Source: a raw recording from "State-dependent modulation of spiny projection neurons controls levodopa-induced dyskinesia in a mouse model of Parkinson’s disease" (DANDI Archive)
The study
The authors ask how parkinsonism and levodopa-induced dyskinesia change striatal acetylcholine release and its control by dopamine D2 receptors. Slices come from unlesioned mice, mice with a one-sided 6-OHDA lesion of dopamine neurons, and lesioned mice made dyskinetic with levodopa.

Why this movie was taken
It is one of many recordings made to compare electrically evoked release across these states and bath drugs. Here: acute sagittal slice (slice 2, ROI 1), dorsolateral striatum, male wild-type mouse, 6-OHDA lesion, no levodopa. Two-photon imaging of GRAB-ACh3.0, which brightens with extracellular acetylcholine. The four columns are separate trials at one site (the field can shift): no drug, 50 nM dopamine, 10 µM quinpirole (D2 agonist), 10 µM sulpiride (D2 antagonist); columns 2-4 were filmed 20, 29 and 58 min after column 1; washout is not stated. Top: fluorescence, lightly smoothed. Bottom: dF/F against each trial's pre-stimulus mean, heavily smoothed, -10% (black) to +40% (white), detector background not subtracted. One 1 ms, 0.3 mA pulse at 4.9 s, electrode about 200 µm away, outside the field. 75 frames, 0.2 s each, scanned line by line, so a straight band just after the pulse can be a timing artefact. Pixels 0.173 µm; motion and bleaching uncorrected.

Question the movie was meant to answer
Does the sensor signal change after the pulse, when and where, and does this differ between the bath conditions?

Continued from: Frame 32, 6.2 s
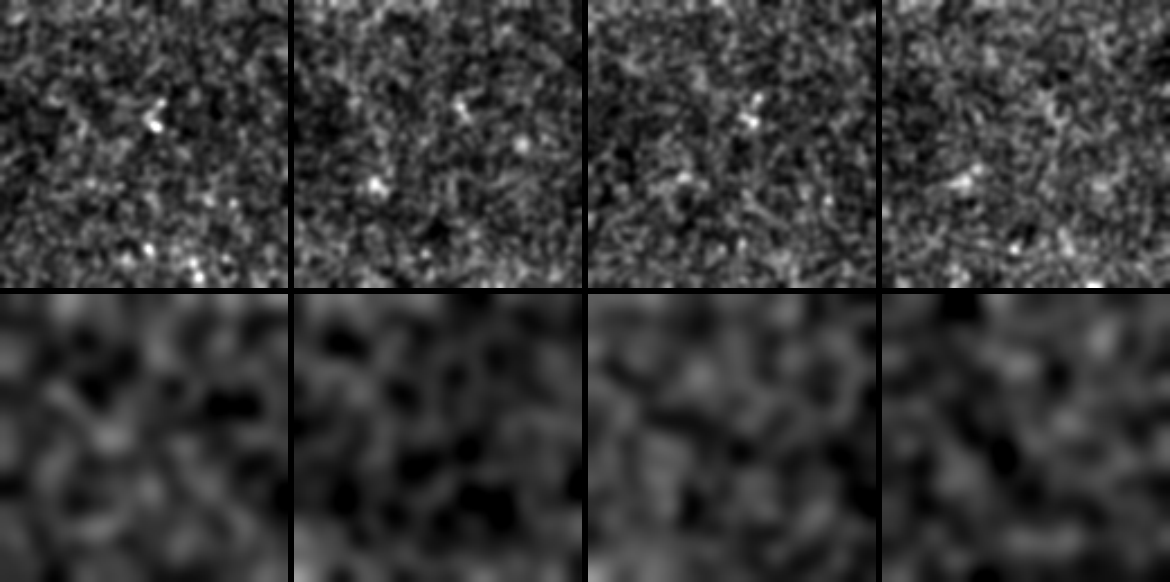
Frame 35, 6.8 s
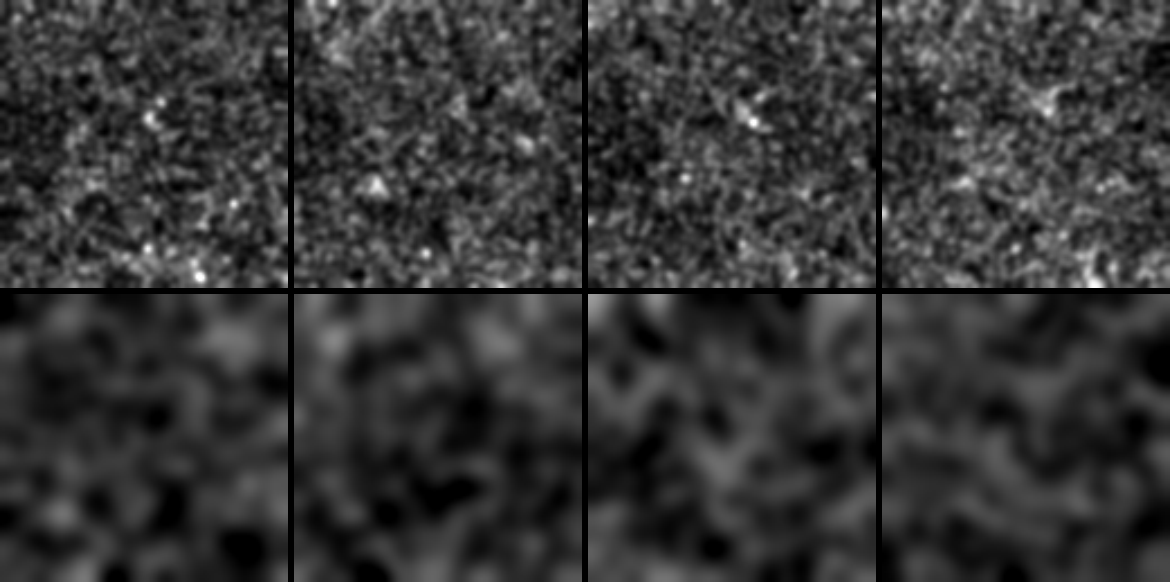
The striatal neuropil has returned to its resting flicker in all four trials, almost two seconds after the pulse, with no sign of renewed acetylcholine release. With no drug, GRAB-ACh3.0 stays at or slightly below baseline from 6.4 s on, so the small tail that lasted to about 6.0 s has ended.

Dopamine's dark centre filled in by 6.4 s, and the dark area low in the field now is smaller. A lasting pause in tonic cholinergic firing should have held the signal down across those frames, so noise explains the dip better. Brief patches under quinpirole also come and go without spreading.

Under sulpiride, the forked process stands out again while its counterpart is bright under quinpirole. Seeing it under opposite D2 manipulations supports a fixed structure rather than drug-dependent release.

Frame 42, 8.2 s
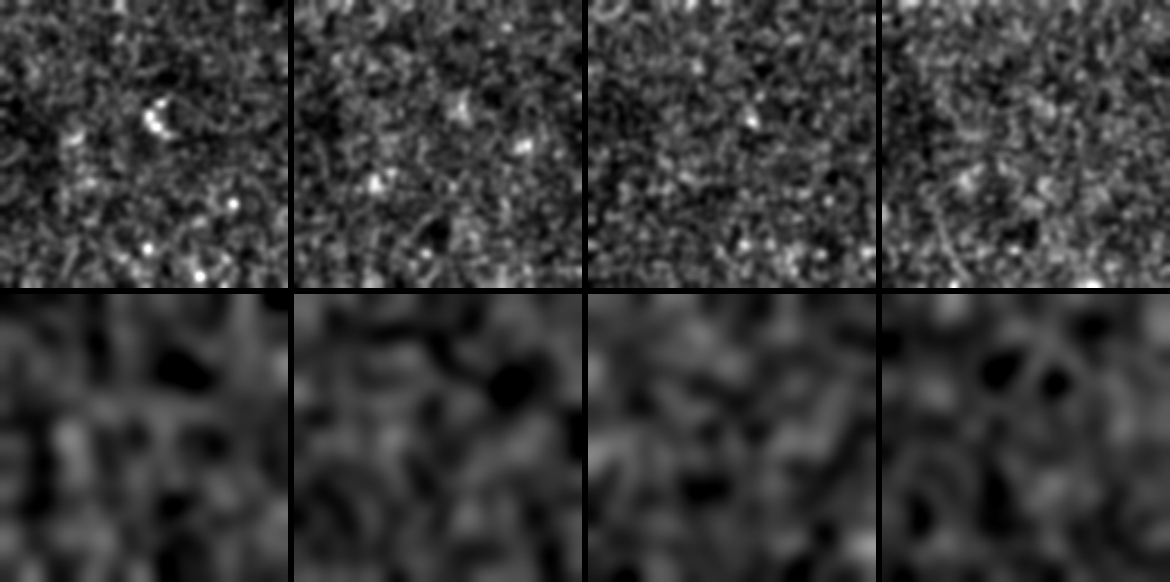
The striatal neuropil stays at rest through 3.3 s after the pulse, with neither a rebound of acetylcholine release nor a lasting dip below baseline. In other work, cholinergic interneurons can pause and then rebound after synchronous activation, partly through dopamine acting on D2 receptors. Here GRAB-ACh3.0 shows no such sequence, although a modest change in tonic firing could hide in the noise. A lift left of centre in dopamine at 7.0 s and an upper-edge patch with no drug at 7.6 s each vanished by the next frame, so neither is convincing release.

The hooked or forked process recurs at nearly the same place in all four trials, strengthening the case that the drugs were compared at much the same site. Under sulpiride, a thin curved line low in the field is clear only now, without a matching dF/F rise, so it may be a process glimpsed through noise or focus drift.

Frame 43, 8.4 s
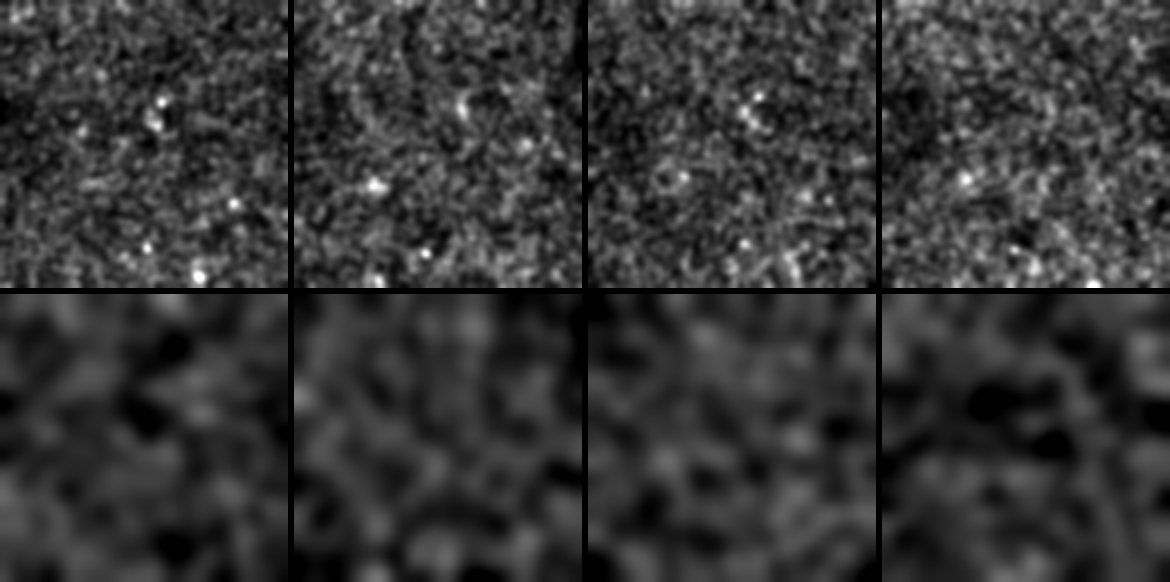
The striatal neuropil remains at rest 3.5 s after the pulse, and the cholinergic axons show no late release in any trial. Under sulpiride, the thin curved line seen at 8.2 s is no longer traceable, and it never had a dF/F rise, so it tells us nothing about D2 control of release. A faint oblique dF/F streak now lies farther right in that trial, but a single appearance at this amplitude is within the flicker.

Dark dF/F patches stay in the upper centre under sulpiride but shift and change shape between frames. A pause in tonic cholinergic firing would more likely lower GRAB-ACh3.0 broadly, because the interneurons' axons overlap densely. Noise, or a fixed process drifting slightly out of focus, is more likely. The forked process is clearer under quinpirole while its hooked counterpart dims with no drug, again without a spreading rise.

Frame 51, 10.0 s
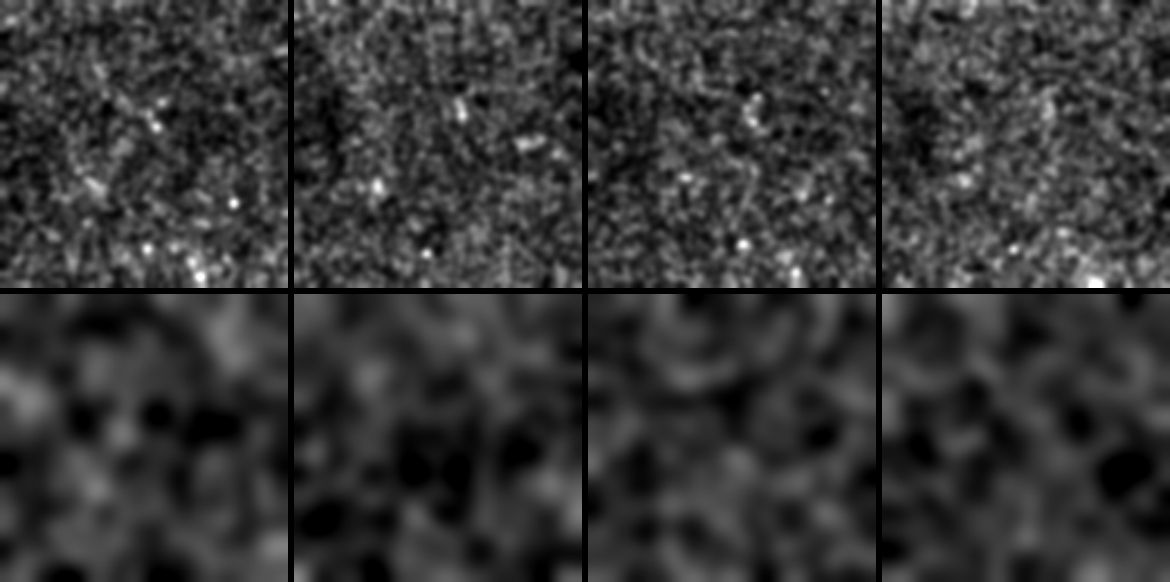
The striatal neuropil stays at rest to 5.1 s after the pulse, so the cholinergic axons have shown one brief response and nothing detectable since. With no drug, modest GRAB-ACh3.0 patches appear in different places at 8.6, 9.0 and 10.0 s without growing into one another. Dopamine's centre darkens only in this last frame, and sulpiride's dark upper-centre patches had broken up by 8.6 s, which weakens a local pause in tonic release there and favours noise.

The hooked process holds its place in every trial, though faint under sulpiride. A dim area to its left also recurs, clearest in the three drug trials and nearer the field edge with no drug. It is probably a cell body or fibre bundle that excludes sensor-bearing neurites. Both landmarks support a shared site with a small shift, making a wholly different patch of tissue an unlikely reason for the drug difference at 5.0 s; rundown or focal depth could still contribute.

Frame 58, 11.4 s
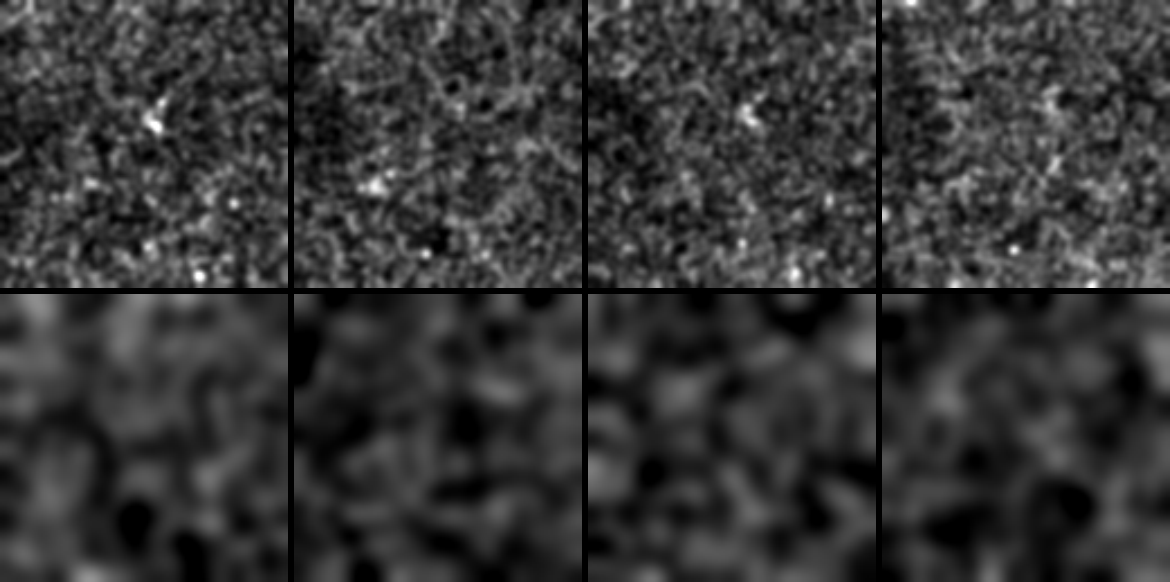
The striatal neuropil stays at rest to 6.5 s after the pulse, and the cholinergic axons show no renewed release in any trial. Dopamine's dark centre at 10.0 s had filled in by 10.2 s, too briefly to support a lasting pause in tonic firing. A compact dF/F patch in dopamine at 10.8 s is centred about 3 µm from a bright punctum and is gone at 11.0 s. That is too far for the punctum's own flicker to explain all of it, but its size is near the top of the resting noise, so it is not good evidence of local release escaping D2 control.

Under sulpiride, the field average has settled a little more than 1% below its pre-pulse level. The decline began before the pulse and has been gradual, so bleaching explains it better than a pause in tonic release. With no drug, the upper neuropil looks slightly raised in this frame, but not beyond earlier fluctuations. The hooked process is clear with no drug and under quinpirole without any spreading rise, so it still marks the shared site rather than active release.

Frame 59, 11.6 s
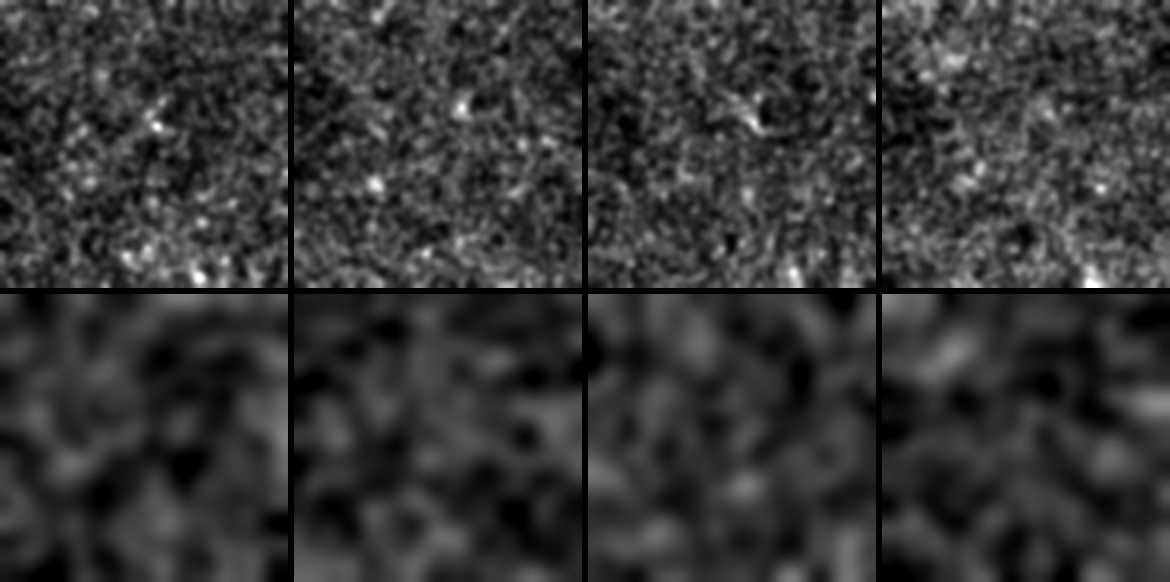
The striatal neuropil remains at rest 6.7 s after the pulse, and the cholinergic axons show no new release in any trial. With no drug, the slight lift in the upper neuropil at 11.4 s has gone within one frame, so it was probably noise rather than a slow return of tonic acetylcholine.

Under sulpiride, modest GRAB-ACh3.0 patches appear toward the upper left and at the right edge, but they are separate and no larger than earlier flicker, so they do not show release freed from D2 control. A bright structure at the lower edge of that trial has also intensified. Similar spots sit in nearly the same place with no drug and under quinpirole, so it is probably another fixed, sensor-rich or autofluorescent landmark. The hooked process's counterpart brightens in dopamine too, without a spreading rise, which again favours sampling noise or slight focus drift over drug-dependent release.

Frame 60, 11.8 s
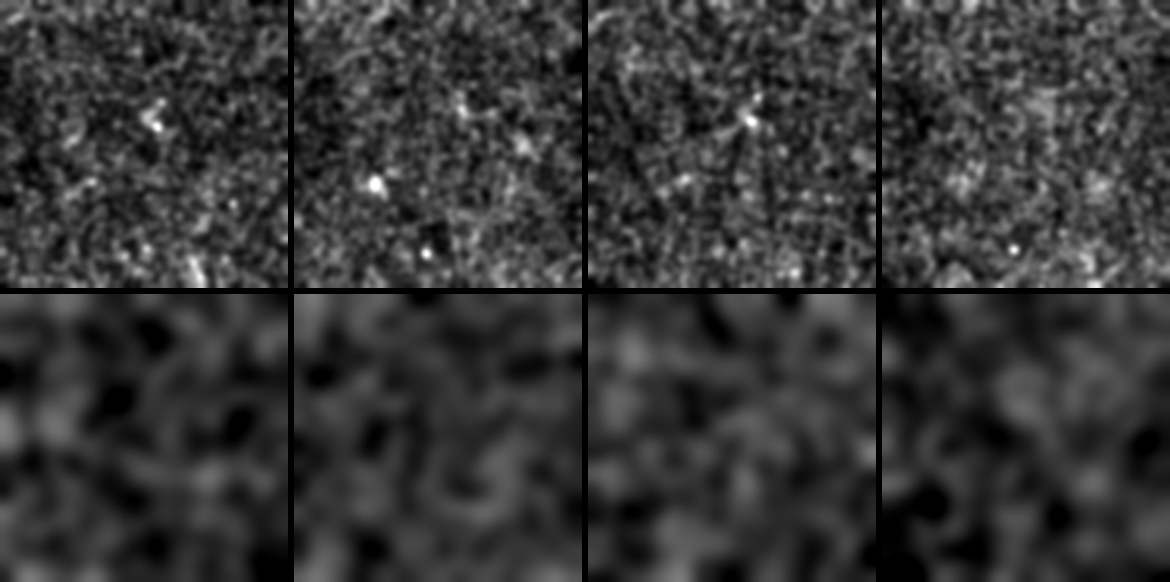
The striatal neuropil remains at rest 6.9 s after the pulse, and the cholinergic axons show no new release in any trial. Under sulpiride, the GRAB-ACh3.0 patches at the upper left and right edge have gone within one frame, replaced by a faint lift right of centre that is no larger than earlier flicker. Their loss supports noise over spontaneous release freed from D2 control.

A compact punctum now stands out low in the sulpiride field, while the bright structure at the lower edge has dimmed. The punctum lies almost where one is bright in dopamine and near the lower puncta with no drug, and it brings no clear dF/F rise around it. It is therefore probably another fixed structure seen through noise or slight focus drift, although a very local, brief release cannot be excluded. The match adds to the evidence for a shared site.

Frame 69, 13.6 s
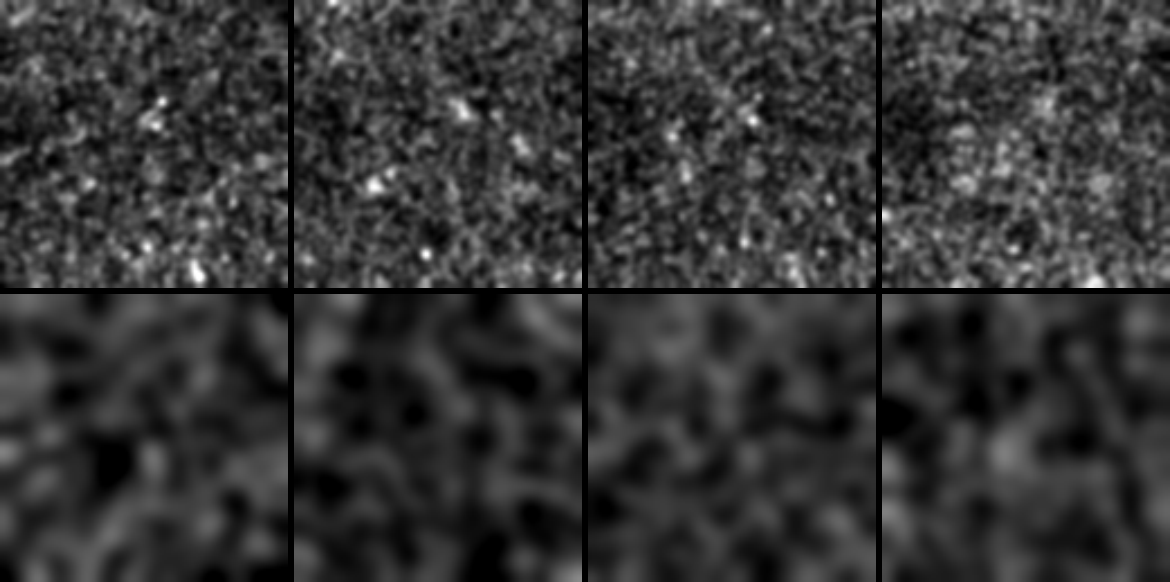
The striatal neuropil remains at rest to 8.7 s after the pulse, with no new tissue-wide acetylcholine release in any trial. The strongest resting event so far is local: with no drug at 12.6 s, a compact GRAB-ACh3.0 patch just beside the hooked process reaches about 26% dF/F and is gone by 12.8 s. It exceeds every resting patch seen earlier away from the field edges. A cholinergic terminal could release this way, since even the evoked rise mostly fell within a frame, but a single frame cannot separate that from rare photon noise or a nearby process moving.

In dopamine, the low punctum is dim at 13.2 s and bright again now at the same spot, while the larger left punctum dims at 12.0 s and the hooked process does not dim with either. Independent flicker fits photon noise on fixed structures better than a focus shift or repeated release. Under quinpirole, a lift low on the right at 13.2 s has gone. Under sulpiride, a grainy cluster beside the recurring dim area brightens now, which is not yet evidence of release freed from D2 control.

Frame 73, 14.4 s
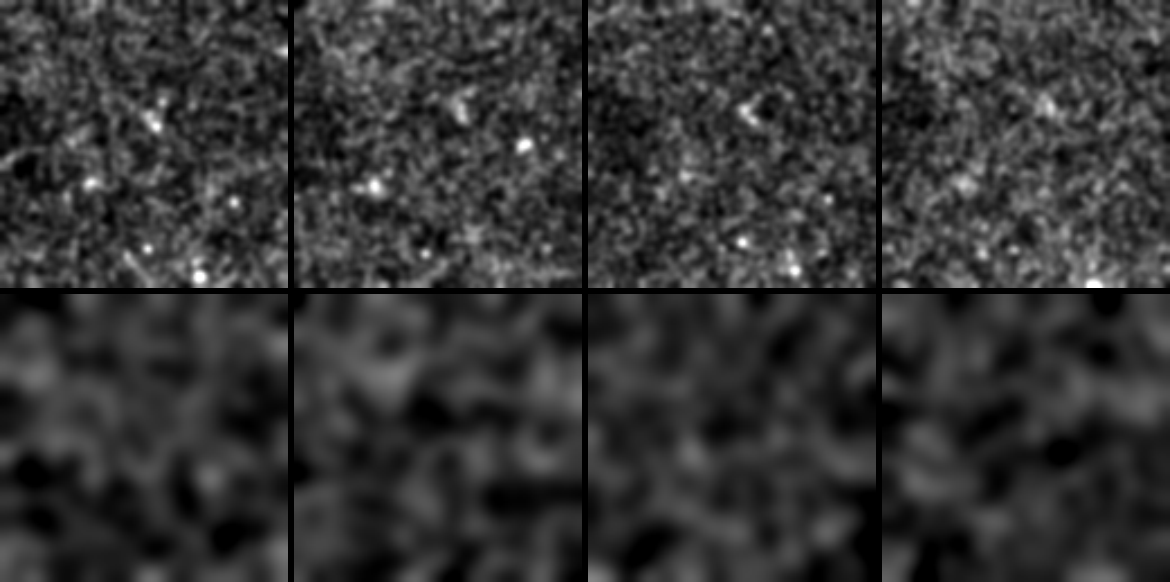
The striatal neuropil remains at rest to 9.5 s after the pulse, and the cholinergic axons show no renewed release in any trial. Under sulpiride, the cluster left of centre had weakened by 13.8 s and was gone by 14.0 s; the patch now farther left does not continue it. It therefore gives no evidence of release freed from D2 control. In dopamine, the right-hand punctum is bright now, but it stays put without a lasting dF/F rise around it.

The fixed landmarks are more useful here. With no drug and under quinpirole, the hooked process and several puncta below it form nearly the same constellation with one small sideways shift, so these two trials probably sample almost the same depth. That makes focus a weaker explanation for quinpirole's missing response at 5.0 s. It leaves D2 suppression of release as the likelier cause, although rundown over 29 minutes and altered axon excitability cannot be excluded.

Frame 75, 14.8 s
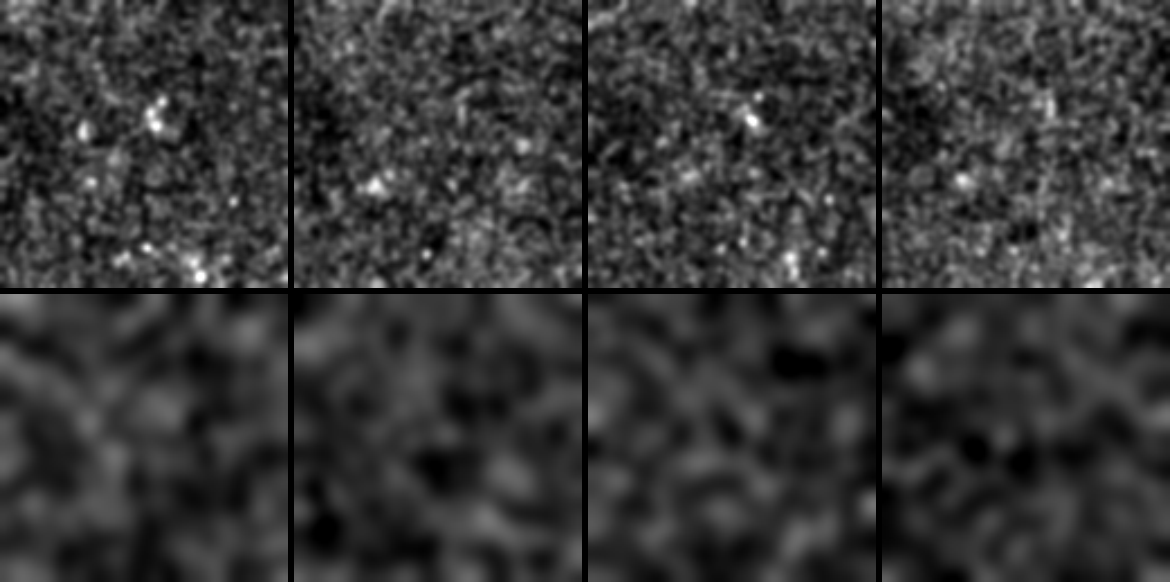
The striatal neuropil ends the recording at rest, 9.9 s after the pulse, with no renewed tissue-wide acetylcholine release in any trial. With no drug, a compact GRAB-ACh3.0 patch low on the right reaches about 23% at 14.6 s over a small cluster of bright grains and is gone now. Like the 12.6 s patch beside the hooked process, it is stronger than any resting patch away from the edges in the three drug trials. Cholinergic terminals releasing spontaneously could do this, but single frames cannot separate that from rare photon noise or a moving process. In dopamine, the right-hand punctum and hooked process have dimmed while the left punctum persists, again without a release-like pattern.

The only convincing event is therefore the brief evoked transient: large with no drug, about two-fifths as large under sulpiride, just under one-fifth in dopamine, and barely resolved in quinpirole. This suggests that D2 receptors can still restrain release after dopamine loss. Single trials in fixed order cannot exclude rundown, and unstated washout leaves sulpiride's partial response open to incomplete reversal.

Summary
In the dorsolateral striatum, cholinergic axons release acetylcholine, acetylcholinesterase removes it, and D2 receptors on the interneurons and their terminals can restrain release. This mouse's 6-OHDA lesion removed most of the dopamine that normally drives that brake. From 0 to 4.8 s the neuropil showed no release that stood out from noise in any trial; tonic release could be hidden in the baselines.

After the 4.9 s pulse, GRAB-ACh3.0 rose at 5.0 s by about 22% across the field with no drug, 9% under sulpiride, 4% in dopamine and at most 1% in quinpirole. The drug-free signal had collapsed to about 7% by 5.2 s, probably through acetylcholine breakdown and sensor unbinding, then held a tail of 2-4% to about 6.0 s. Sulpiride was still about 3% up at 5.2 s and at baseline by 5.4 s. From 6.2 to 14.8 s there was no rebound, sustained pause or second tissue-wide release. A decline of a little over 1% under sulpiride began before the pulse and fits bleaching. Recurring puncta and a hooked process flickered independently in place, so they mark fixed structures at much the same site.

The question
The sensor signal changes after the pulse, and the change differs between baths. Relative to no drug, the 5.0 s rise is about two-fifths under sulpiride, just under one-fifth in dopamine and about one-twentieth, barely resolved, in quinpirole. The strong band at 5.0 s and the dark left strip that brightens at 5.2 s probably reflect scan timing, so they do not map release sites or give a reliable peak.

The differences fit D2 suppression that survives the lesion. No drug and quinpirole share almost the same focal plane, which makes focus a poor explanation for quinpirole's loss. Recovery in the last, sulpiride trial argues against rundown alone, although single trials in fixed order leave it possible. A second lesioned mouse in the dataset gave the same order: about 25% with no drug, 17% sulpiride, 7% dopamine and none resolved in quinpirole. An unlesioned slice differed, with only about 3% before drug and 10% under sulpiride. Sulpiride did not exceed the drug-free response after the lesion, so the contrast fits loss of ongoing D2 tone, but it compares single slices from different mice.

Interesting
1. Dopamine at only 50 nM cut the response by about four-fifths, although less completely than 10 µM quinpirole. D2 receptors may be supersensitive, or lost dopamine uptake may leave more bath dopamine at the terminals. Confidence is moderate for the suppression, which recurred in a second lesioned mouse, and low for supersensitivity, because no unlesioned dopamine trial was compared. Dose-response curves in lesioned and unlesioned slices, with interleaved vehicle, D2 block and uptake block, would test this.

2. The drug-free signal mostly collapsed within about 0.2-0.4 s, then kept a small tail to about 6.0 s, without a visible rebound or pause. A similar tail followed the drug-free pulse in a second lesioned mouse. Acetylcholine clearance may remain fast after dopamine loss, with the tail from residual transmitter, sensor unbinding or extra firing. I am confident about the time course but not its cause. Faster line scans, a cholinesterase inhibitor and cell-attached recordings of interneuron firing would separate these.

3. With no drug, compact patches at 12.6 s, beside the hooked process, and at 14.6 s, low on the right, each lasted one frame and exceeded every resting patch away from the edges in the drug trials. They could be spontaneous local release, but confidence is low: photon noise or movement could do the same, and comparable single-frame patches occur in other recordings. Long, faster recordings should show events recurring there, and a sensor-blocking muscarinic antagonist should abolish them; tetrodotoxin would test whether they need spikes.

